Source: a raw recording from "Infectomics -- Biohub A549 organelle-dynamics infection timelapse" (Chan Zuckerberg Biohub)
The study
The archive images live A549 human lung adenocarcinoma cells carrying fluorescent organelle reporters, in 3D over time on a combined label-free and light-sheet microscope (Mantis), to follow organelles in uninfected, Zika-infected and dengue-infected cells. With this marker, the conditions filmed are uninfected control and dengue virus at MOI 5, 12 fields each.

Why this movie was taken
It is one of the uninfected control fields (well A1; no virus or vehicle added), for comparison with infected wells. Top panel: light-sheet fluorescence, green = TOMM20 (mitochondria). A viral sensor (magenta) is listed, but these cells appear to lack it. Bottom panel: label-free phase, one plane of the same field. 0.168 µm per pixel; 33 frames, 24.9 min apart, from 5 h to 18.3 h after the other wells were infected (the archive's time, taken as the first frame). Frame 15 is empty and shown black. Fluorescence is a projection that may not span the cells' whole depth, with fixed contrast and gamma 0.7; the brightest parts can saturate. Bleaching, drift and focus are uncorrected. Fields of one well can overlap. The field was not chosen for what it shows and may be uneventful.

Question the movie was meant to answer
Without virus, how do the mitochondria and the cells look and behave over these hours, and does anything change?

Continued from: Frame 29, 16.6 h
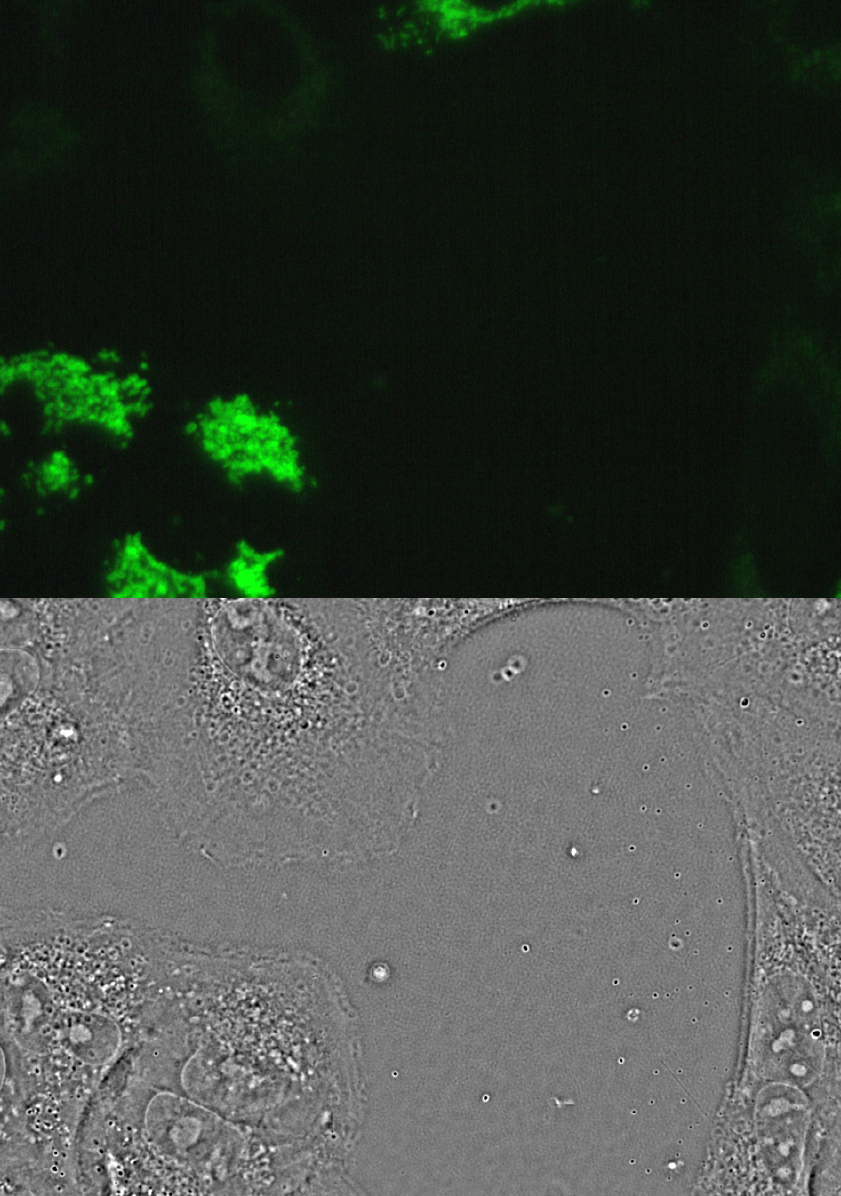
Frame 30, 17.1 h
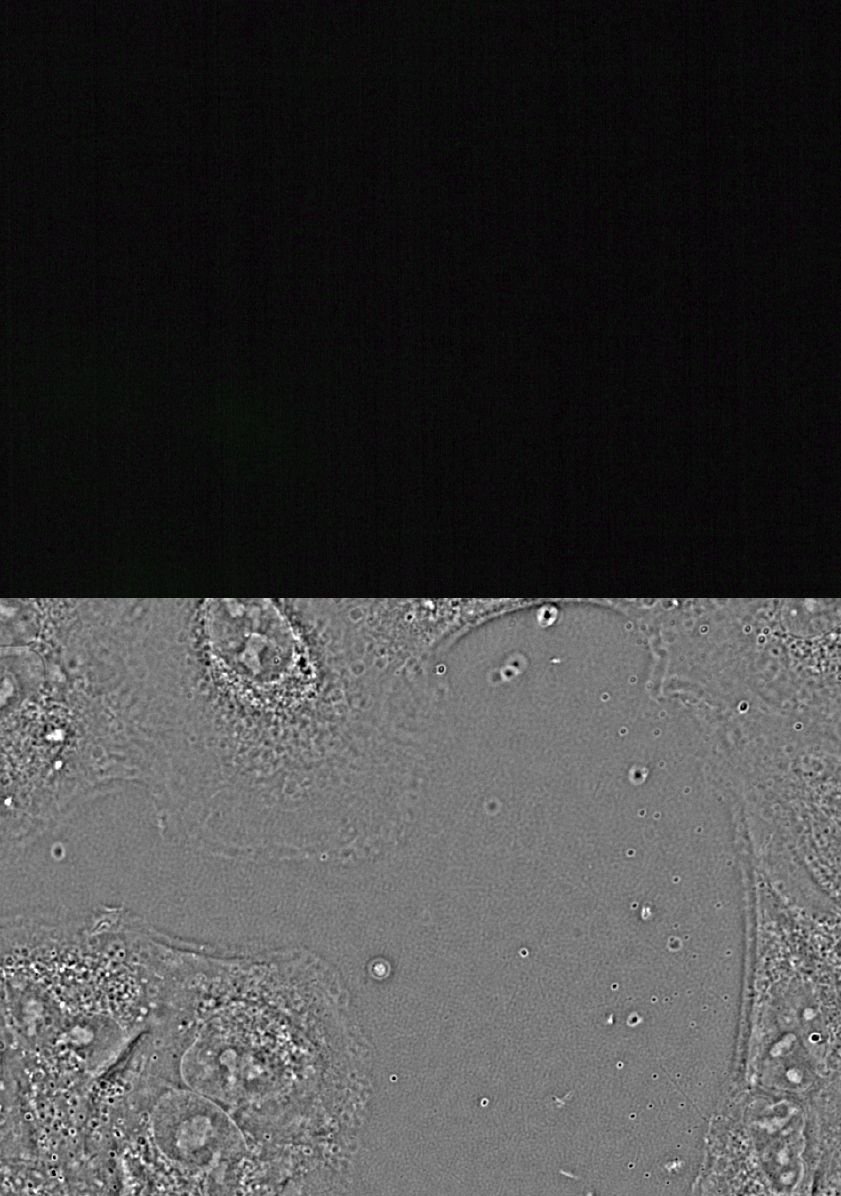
The upper cell is consolidating its recent advance. Its broad lamella still fills the former concavity and the foremost margin barely moves, so the gain has outlasted the short-lived ruffles, probably because new adhesions hold. Its vesicles, which had fanned toward the front, now crowd tightly around the gap-facing side of the nucleus. Inward transport along microtubules or renewed contraction of the cell body could do this, though a focal shift may exaggerate it. The nucleus keeps its outline and nucleoli.

In the lower left, the free edge of the granular pair changes from a smooth, banded rim to a broader, irregular fringe, suggesting renewed spreading. The migrator raises a small ruffle at its outer edge, and the dark boundary between it and the pair shortens to a slit, so tension along their contact is probably shifting again. Both nuclei of the pair remain intact, with nucleoli.

TOMM20 vanishes from every cell without visible damage, as in earlier imaging failures, so mitochondria cannot be assessed. No division or death is visible.

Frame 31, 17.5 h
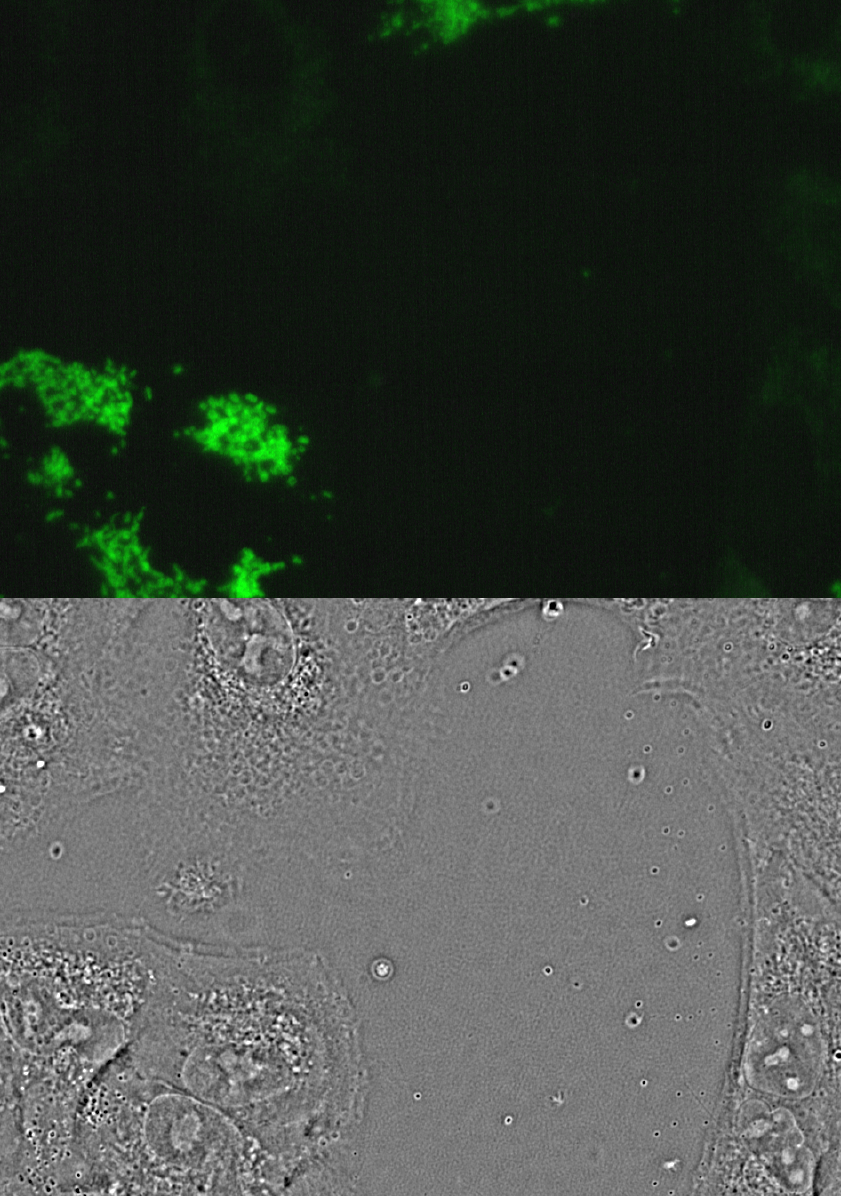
The upper cell is reaching toward the lower-left island. A granular, spiky patch about 14 µm wide rises within one interval just beyond its former front, leaving only a few micrometres before the neighbours' margin. This is probably another actin-driven ruffle on a lamella too thin to trace fully, and no contact is established. The vesicles that crowded its nucleus at 17.1 h spread frontward again, so that compaction was brief, whether from contraction or focus.

In the granular pair, the irregular fringe has become a straighter, banded rim, so the suggested renewed spreading did not last. The seam now resolves as a line separate from the lower nucleus's own outline, as a border between two cells would. The migrator's small ruffle has flattened, while its dark boundary with the pair lengthens again, suggesting fluctuating tension.

TOMM20 returns in the same cells, confirming the 17.1 h imaging failure. Mitochondria still cap the upper nucleus as mostly rounded profiles, while two groups flank the lower nucleus, which is intact with a nucleolus; the left group contains short, branching rods. The migrator keeps its main mass and perinuclear cluster. There is no wholesale fragmentation, division or death.

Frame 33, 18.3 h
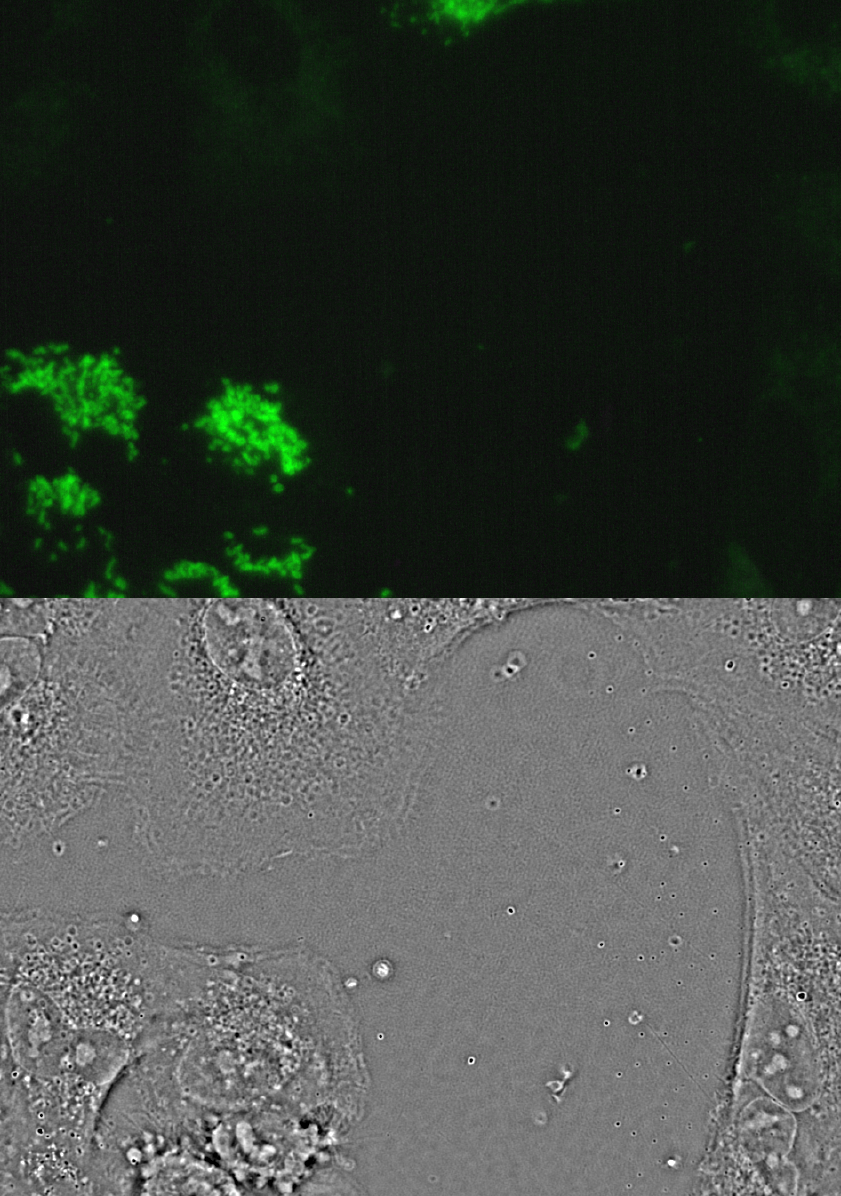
The lower cell of the granular pair probably enters mitosis and begins dividing. By 17.9 h it has pulled up into a thick, sharply bounded dome with fine retraction fibres trailing behind, as when cortical actomyosin stiffens and adhesions loosen. Its nuclear outline is gone and its dense TOMM20 groups have dispersed into separate short rods and curls, as expected from the fission that accompanies mitosis (PMC8595210). By 18.3 h two blebbing lobes lie side by side with a separate curved TOMM20 band near each, consistent with cytokinesis distributing mitochondria to both daughters; in other dividing cells, mitochondria gather toward the cleavage furrow (PMC3749163). Chromosomes are not resolved and part lies out of view, so apoptotic blebbing cannot be excluded, but another control field of this well shows the same order, from rounding to paired lobes within one interval.

The upper nucleus stays flat and interphase-like with its mitochondrial cap, so the two nuclei belong to separate cells.

The upper cell's spiky patch settles into a thin lamella that stops several micrometres short of the lower-left island. The migrator extends a mitochondrial strand at 17.9 h, then largely withdraws it. At the lower right, one nucleus is now deeply lobed against its neighbour, perhaps from crowding. Without virus, mitochondria keep redistributing, with no progressive fragmentation across the field.

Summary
Uninfected A549 cells reshape their edges and redistribute mitochondria for 13 h while mostly staying spread and healthy. TOMM20 marks mitochondrial outer membranes, which stay gathered around nuclei as clumps, short rods and rounded profiles. One lower-left cell moves toward its granular neighbours (6.2–7.1 h), carrying its mitochondria about 11 µm, then stalls at the contact. The upper cell repeatedly raises short-lived ruffles. Those at 5.0 and 8.3 h settle with little gain, but two are followed by lasting advance: the 12.1 h ruffle leaves a protrusion that keeps most of its roughly 14 µm, and after the 15.4 h ruffle the lamella beside it fills in by 12–15 µm and holds, probably because new adhesions resisted edge tension. Across the gap, a lower-right cell contracts at 12.1 h and respreads by 13.3 h. At 17.9 h the lower cell of the granular pair rounds and its mitochondria disperse as short rods; at 18.3 h it forms two blebbing lobes, each with a TOMM20 band, probably cytokinesis. Losses of TOMM20 at 5.4, 9.2, 10.4, 14.6 and 17.1 h affected all cells and reversed, while another field of the same well stayed bright at those times, so they reflect imaging failures.

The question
The movie answers partly. Without virus, mitochondria stay perinuclear and shift locally, as comparison of 5.0, 8.7, 12.5, 15.0 and 16.6 h shows; there is no progressive fragmentation or field-wide collapse. Cells remain adherent with intact nuclei, ruffle, migrate slightly and probably divide once (17.9–18.3 h); no death is established. The late mitochondrial dispersal in the rounded cell therefore occurs without infection, and another control field of this well shows the same dispersal in a rounded cell that then splits in two. The answer is limited because only a few cells express strongly, fluorescence fails at several times, and 25-minute sampling cannot follow fusion, fission or individual transport. Membrane potential and respiration are not measured, and one field cannot define control variability or a virus effect.

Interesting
1. The probable division separates two closely apposed nuclei with mirrored mitochondrial masses that never join: one nucleus's cell rounds up while the other stays interphase-like, and a border between them is traceable from 14.6 h. They were therefore probably two tightly apposed cells, perhaps sisters. Confidence is fairly high for division and for two cells, low for sisterhood. A membrane dye and histone reporter, with earlier and longer filming, would test these, and would show how evenly TOMM20-labelled mitochondria are shared.

2. The upper cell's tall ruffles mostly appear in single frames, yet only some leave lasting ground: the 12.1 and 15.4 h bursts do, while the 5.0, 8.3 and 15.0 h bursts do not. Adhesion maturation, rather than protrusion itself, may limit migration. Confidence is high for the different outcomes and low for the mechanism; no rhythm can be claimed, because ruffles shorter than the 25-minute interval are missed. LifeAct with paxillin imaging every 30 s, plus Rac or myosin inhibition, would test this.

3. TOMM20 strength differs greatly between neighbours that look equally healthy. Variable reporter expression is likely, though projection depth may contribute; confidence is moderate. If bright cells differ physiologically, scoring only them could bias infection comparisons. Antibody staining for endogenous TOMM20 and another mitochondrial protein, with full-depth stacks, would separate these explanations.

